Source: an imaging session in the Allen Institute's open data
# When the world slides forward, a still mouse pushes and its V1 turns up

This mouse almost never ran, and it had no task. Yet whenever a screenful of dots drifted from behind it towards its nose, it was likely to shove its wheel by a millimetre or two. Its pupil widened, and its primary visual cortex (V1) became more responsive for several seconds. Half of V1's direction-tuned cells preferred that one direction, but the bias arrived late, and part of it seems to come from the animal's reaction.

Other cells answered a small patch of dots and fell nearly silent when dots filled the rest of the screen, whichever way they moved. One of them, in a higher visual area, was as active during the patch as the 167 other cells recorded there combined.

## The system and the experiment

Motion across the whole retina usually means that the animal has moved. Motion in one small region usually means that something else has. In the mouse, V1 passes motion signals to a ring of higher areas, including the anterolateral (AL), anteromedial (AM) and rostrolateral (RL) areas. Inhibition from the surround of each receptive field helps to separate small things from large ones.

The session, from the Allen Institute's OpenScope programme, followed 644 excitatory neurons in layer 2/3 of a four-month-old female for 69 minutes. There were 224 in V1, 168 in AM, 77 in AL and 175 in RL. Each area was imaged at two depths between 123 and 239 µm, about 11 times a second, with the calcium indicator GCaMP6f. "Activity" below means firing inferred from calcium, and timings are good to about a tenth of a second.

After receptive-field mapping, gratings and two minutes each of grey and black screen, the mouse saw 2,024 one-second displays of moving dots, half a second apart, apparently on a dark background. The dots filled the screen, or a central patch roughly 20° across, or both, with patch and field moving in different directions. Most full-field trials below contained such a patch. Usually all the dots, or 60% of them, moved together; this share is called coherence. The screen is taken to face the right eye, as is standard on these rigs. Front-to-back motion is then what a walking mouse sees, and back-to-front motion is its reverse.

All measurements are from this one mouse. Other work is cited as such, and the mechanisms are interpretations.

## 1. One direction of flow moves the body

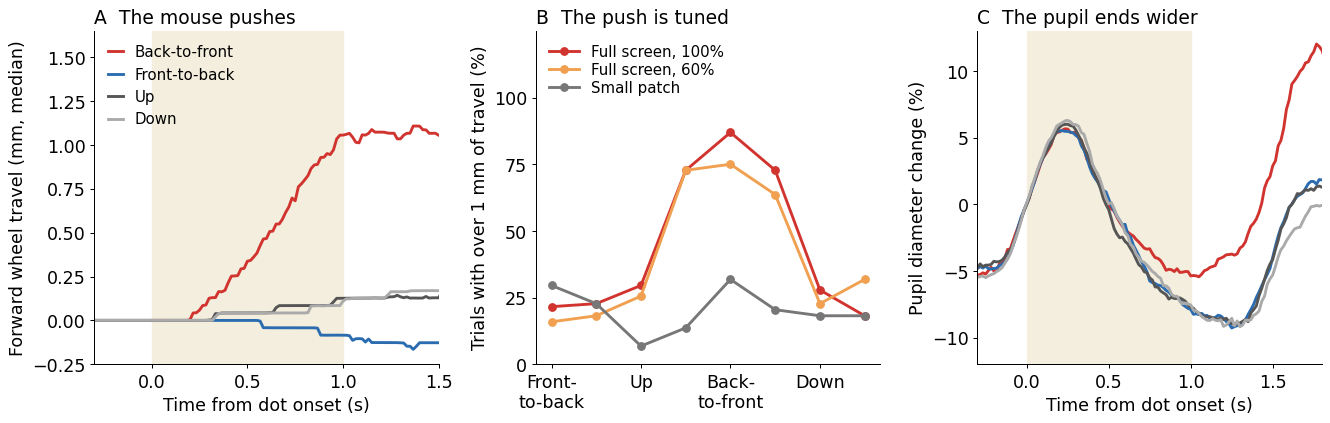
Averaged second by second, the wheel turned faster than 1 cm/s for only 1% of the session. On a scale of millimetres, however, it was busy. Fully coherent back-to-front flow moved it by more than 1 mm on 87% of 176 trials. The other three cardinal directions did so on 26% of trials, the same as incoherent dots (27%).

The movement typically began 0.33 s after the dots appeared and spanned 2.7 mm. It could start in either direction, but by the end of the stimulus the wheel had moved forward on 81% of trials. The reaction was broadly tuned, occurring on 73% of trials for each neighbouring diagonal, and it survived 60% coherence (75%). It depended on a large stimulus: the patch alone, moving the same way, gave only 32% across both coherences. Back-to-front gratings also triggered it, on 6 of 7 trials against 15 of 73 for other directions. It habituated only a little, from 88% of trials in the first quarter of the dot sequence to 70% in the last.

The pupil constricted to full screens of dots, but less so for back-to-front flow. It was 3% wider than for the other directions when the dots ended, and about 10% wider three-quarters of a second later. It widened even on still trials, those on which the wheel moved less than 1 mm.

One explanation is a stabilising reflex. Back-to-front flow is what an animal sees when it slips backward, and pushing forward would correct the slip. With only one eye stimulated, an attempted turn is equally possible, and so is a startle. Brainstem nuclei that stabilise gaze are known to favour this same direction, as do the cortical neurons that project to them (Liu and colleagues, 2023). That they also drive this push is a guess.

## 2. V1's favourite direction arrives late and outlasts the stimulus

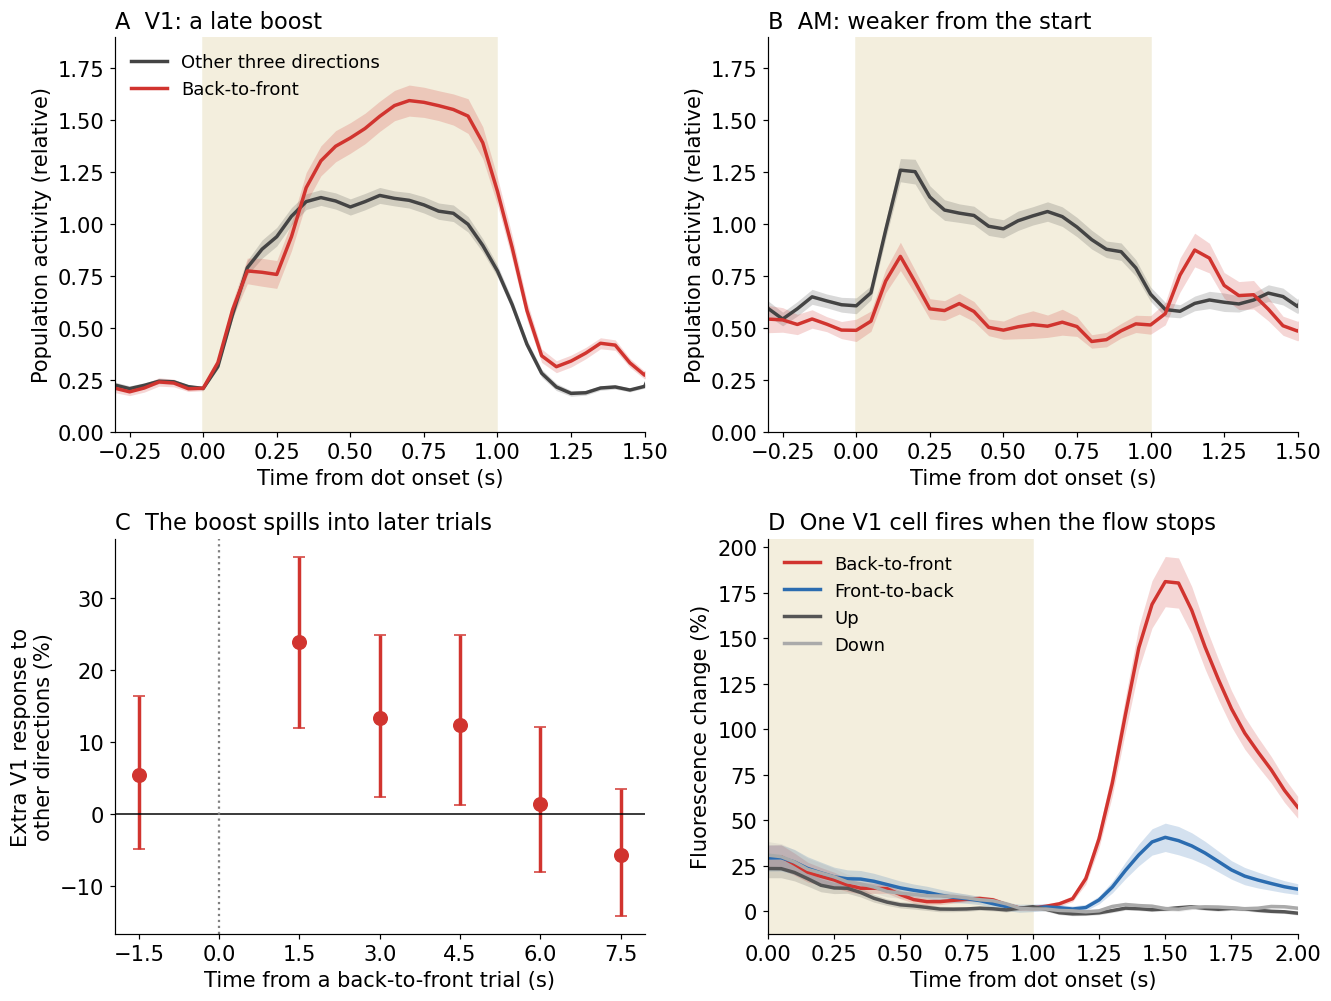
Of 70 V1 cells tuned to the direction of the full field, 35 preferred back-to-front, twice the share expected by chance. The population's time course (panel A) shows that this bias was absent from the first visual response. In the first 0.3 s, back-to-front flow evoked 8% less activity than the other directions, an insignificant difference. Of 32 cells already tuned in that early period, only 4 preferred it, while 18 preferred front-to-back.

The extra activity appeared at 0.4 s, just after the push began. In the second half of the stimulus it amounted to 43% (95% interval 31–56%). It was similar at both depths, and 26% remained without the ten most influential cells. AL and AM, imaged at the same time, showed no such rise, which argues against a general shift of the brain under the microscope.

The boost then spilled into later trials (panel C). V1's response to other directions was 24% larger on the next trial and about 13% larger on each of the following two. The effect had gone by 6 s. Even a repeat of back-to-front flow evoked 25% more, the opposite of what adaptation would produce.

Movements at other times came with a similar gain. When the mouse happened to move during the other directions, V1 was 38% more active. Allowing for movement and pupil size cut the back-to-front advantage, across both coherences, from 42% to 15%. The size of the movement accounted for that drop, and the pupil alone explained only about a quarter of the advantage.

Some results resist a simple motor account. On the 67 still back-to-front trials the boost was undiminished (47%), although the wheel typically crept 0.6 mm, against 0.2 mm on other still trials. Among trials matched for movements of up to 2 mm, it was about 30%. With movement and pupil allowed for, 34 of 78 tuned cells still preferred back-to-front, well above an even split. The cells most boosted by this direction were only loosely those most boosted by movement (correlation about 0.2). Responses to the small patch also showed no clear carry-over.

The late start and the carry-over suggest that the flow rouses the animal, and that arousal raises V1's gain. Acetylcholine, noradrenaline and the interneurons that release pyramidal cells from inhibition are the usual candidates. Sounds are known to drive V1 through a similar behavioural detour (Bimbard and colleagues, 2023). Here a visual stimulus may do so, inflating what looks like direction tuning. A slowly building visual preference could also supply much of the boost, and this session cannot fix the share of each.

## 3. AM leans the other way, and does so at once

AM responded least to the cardinal direction that moved the mouse (panel B above). Its activity during fully coherent back-to-front flow was 37% below that for other directions in the first 0.3 s, and 47% below later. The difference was present by 0.1 s, before any push, and persisted on still trials. It is therefore probably visual. A few very active cells exaggerated it, and without the five most influential the late deficit was 22%.

Of AM's 55 tuned cells, 37 preferred front-to-back or downward motion, a modest excess over the half expected by chance. So did 23 of 31 in AL. AM's summed activity was also about 40% higher for fully coherent than for incoherent dots, but two very active cells carried most of this. The rest of AM, like V1, showed no reliable difference.

The receptive fields of AM's cells lay about 25° below the screen's centre, where the ground streams backward and downward as a mouse walks. Other work finds AM especially sensitive to coherent motion, and the lower visual field more so than the upper (Sit and Goard, 2020). A plausible guess is that this part of AM favours the flow of ordinary forward travel.

## 4. A few cells report the motion that has just ended

One V1 cell, 225 µm deep, was quiet during the dots and fired when they vanished (panel D above). It did so after 62% of fully coherent back-to-front trials, after 15% of front-to-back trials, and after none of 352 upward or downward trials. Its burst began about 0.2 s into the gap and, after back-to-front flow, raised its fluorescence by 180% on average.

The push did not explain this. Across both coherences, the cell fired after 39% of back-to-front trials with a still wheel and 46% with a moving one. It fired after only 8% of trials in which the mouse moved during other directions. The same cell came alive when the screen went black for two minutes. Starting 3.6 s into the darkness, it was strongly active for 47% of that period, against 0.2% of the time on grey.

It was the clearest of 25 cells, in V1, AM and AL, that were more active after full-field dots than during them. In 13 of these the after-response depended on direction, and 9 favoured back-to-front. Rebound from direction-tuned inhibition would produce such a brief negative image of the motion. So might a cell that likes both darkness and arousal, and this session cannot separate the two.

## 5. Patch cells are vetoed by a background, however it moves

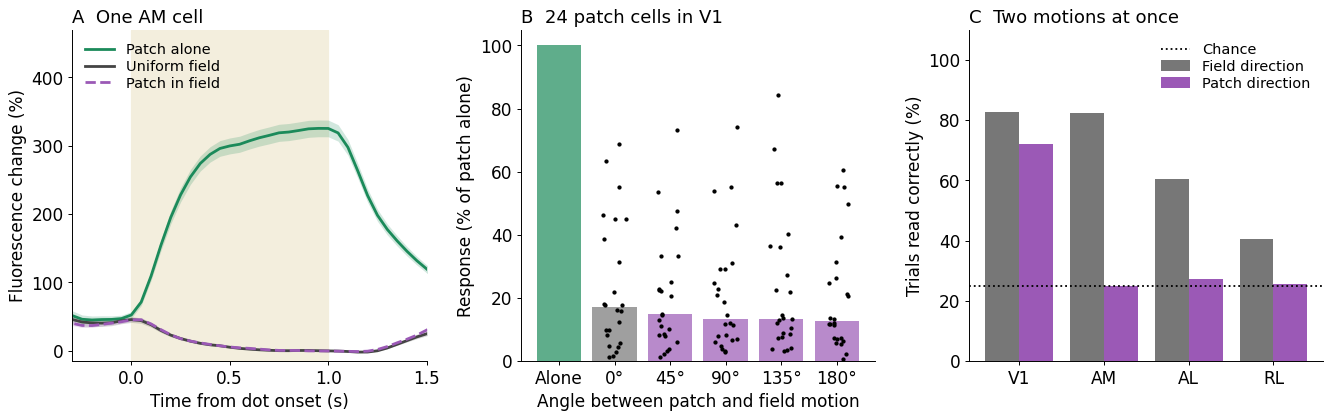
The V1 receptive fields clustered about 9° from the centre of the patch, near its edge. Among the V1 cells, 79 (35%) responded more to the full field than to the patch. Another 24 (11%), the patch cells, did the reverse. Seven cells in AM and two in AL also preferred the patch. Strong suppression was a minority trait: of all V1 cells excited by the patch, about 30% lost half their response or more when the field was added.

In most patch cells the veto was nearly complete. A background left the median cell 8–17% of its response, measured on trials not used to pick the cells. Its direction made no difference (panel B). The median cell kept 17% when everything moved together and 13% when patch and field moved in opposite directions. Incoherent dots suppressed them just as well. A stationary background was never shown, so the veto may not need motion at all. Only 4 of the 24 were tuned to the direction of the patch itself.

The extreme case was in AM, 151 µm deep (panel A). This cell more than doubled its fluorescence on 75% of 396 patch trials, and on just one of 1,628 trials with a full field. It ignored direction and coherence. Its receptive field lay on the patch, unlike those of most of its neighbours, and it supplied 48% of all the AM activity recorded during patch trials.

A full screen of dots is brighter than a patch, so brightness is a rival explanation. Suppression was evident within 0.1 s, too early for the pupil, though not for adaptation in the retina. The better evidence is that the V1 patch cells also responded 15 times more to small gratings than to full-screen gratings, where mean brightness should be equal. For the field-preferring cells that ratio was about 2.

These cells seem to signal that something small is present and alone. Somatostatin interneurons, which pool activity over a wide region and suppress layer 2/3 cells (Adesnik and colleagues, 2012), could supply such an indiscriminate veto. The superficial superior colliculus behaves differently: its excitatory cells are enhanced by an opposing surround (Barchini and colleagues, 2018). V1 showed no such general enhancement here, though few of its receptive fields were centred on the patch. Eight cells responded more as the two directions diverged, and five responded less.

## 6. Other V1 cells keep track of the patch

Silencing the patch cells did not erase the patch from V1. With both motions on screen and fully coherent, V1's activity identified the field's direction on 83% of held-out trials and the patch's direction on 72%, where chance is 25% (panel C above). Forty-six V1 cells were tuned to the direction of the embedded patch, and only three of them were patch cells. Largely separate cells thus report that an object is isolated and which way it is going.

AM identified the field's direction as well as V1 did (82%) but was at chance for the patch (25%), and no better when the patch was alone. AL gave 61% and 27%. This looks like a hierarchy that discards local detail, but geometry is a sufficient explanation. Half of V1's 70 mapped receptive fields lay within 15° of the patch centre, against 2 of 40 in AM and none of 31 in AL. The higher areas were mostly looking elsewhere.

## 7. The RL site nearly ignores the screen but brightens with twitches

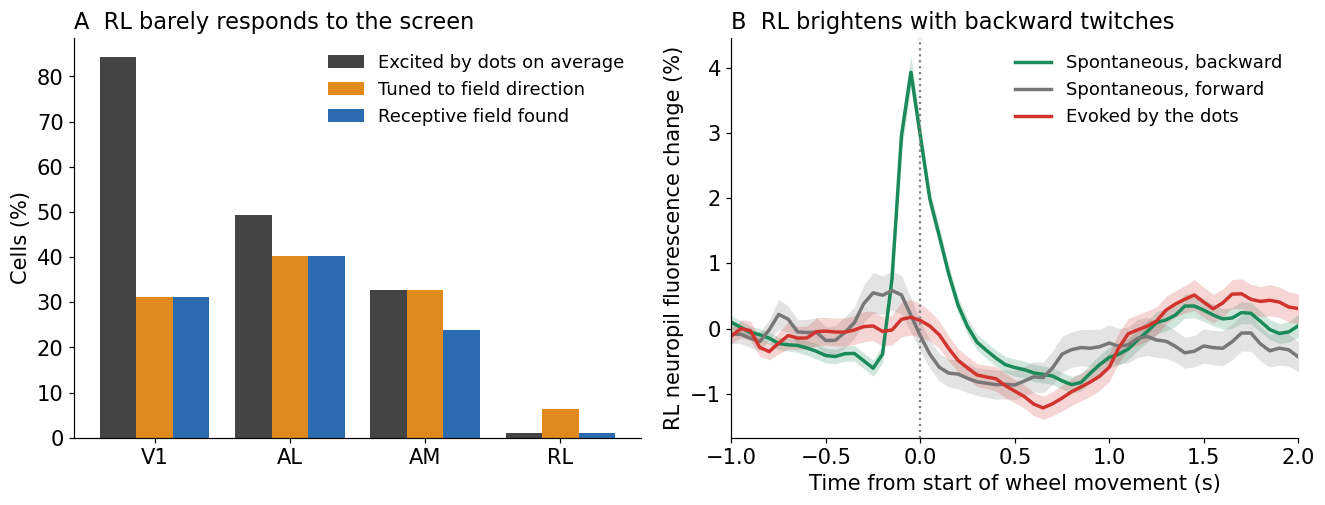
Dots excited 84% of V1 cells, 49% of AL cells and 33% of AM cells on average, but only 2 of 175 cells in RL. Two RL cells had a detectable receptive field, no more than chance would give, and 11 were tuned to direction. Together RL's cells identified the field's direction on 41% of trials, mainly by picking out the one that moved the mouse. The tissue was alive: its cells produced a median of 0.8 large calcium transients a minute, close to AL's 0.9.

RL's clearest signal came with the body's movements. Around 342 spontaneous twitches that began with a backward jerk of the wheel, its neuropil, the mesh of axons and dendrites between cells, brightened by 3.9%. The signal peaked just as the wheel began to move and was over within about 0.3 s. At that moment AM's neuropil had risen by 1.2% and V1's not at all; V1 peaked 0.3 s later. Forward twitches gave less than 1% in RL, as did the larger movements evoked by the dots.

RL borders the whisker cortex, and its front part carries a whisker map (Matsumoto and colleagues, 2025). This site may receive touch or motor input tied to one particular gesture, and its visual fields may lie off the screen. The evidence is limited, though. Cell bodies brightened no more than the neuropil, so the signal may reflect input without local firing. It was weak for the 17 such twitches in darkness, and a local movement of the tissue cannot be excluded. A large survey found cellular responses to fidgets to be similar across visual areas (Ramadan and colleagues, 2022).

## 8. The code is sparse, staggered and intermingled

Although most V1 cells responded on average, only 7.7% gave a clear transient on any one full-field trial. In AL and AM the figures were 3.6% and 3.1%. The median V1 cell produced 2.5 large transients a minute, and 27 of the 224 cells supplied half of the activity.

Timing depended more on the stimulus than on the kind of cell or the area. V1's patch cells reached half their peak response to the patch in about 0.1 s. Field-preferring cells took about 0.2 s to do so for the full field, in V1, AL and AM alike, so no order of areas was visible. Yet the 27 field-preferring V1 cells that also answered the patch were fast for it, taking 0.10 s against 0.19 s for the field. Early inhibition from the surround may hold back the response to a large stimulus. Within V1, full-field responses were staggered from about 0.1 to 0.4 s, and among strongly responding cells the timing was repeatable across separate halves of the trials (correlation about 0.8).

Position mattered little. Neighbours were no more alike in preferred direction than distant cells, and patch cells did not cluster. Trial-to-trial fluctuations in V1 correlated at 0.04 for cells within 50 µm, and at 0.03 for cells more than 200 µm apart or at different depths. Between areas the correlation was only 0.005–0.015. Cells that want an isolated patch therefore sit among cells that prefer the full field, typically within 30 µm of one. These neighbours probably differ in how strongly the surround inhibits them, and perhaps in how much of each receptive field the patch covers.

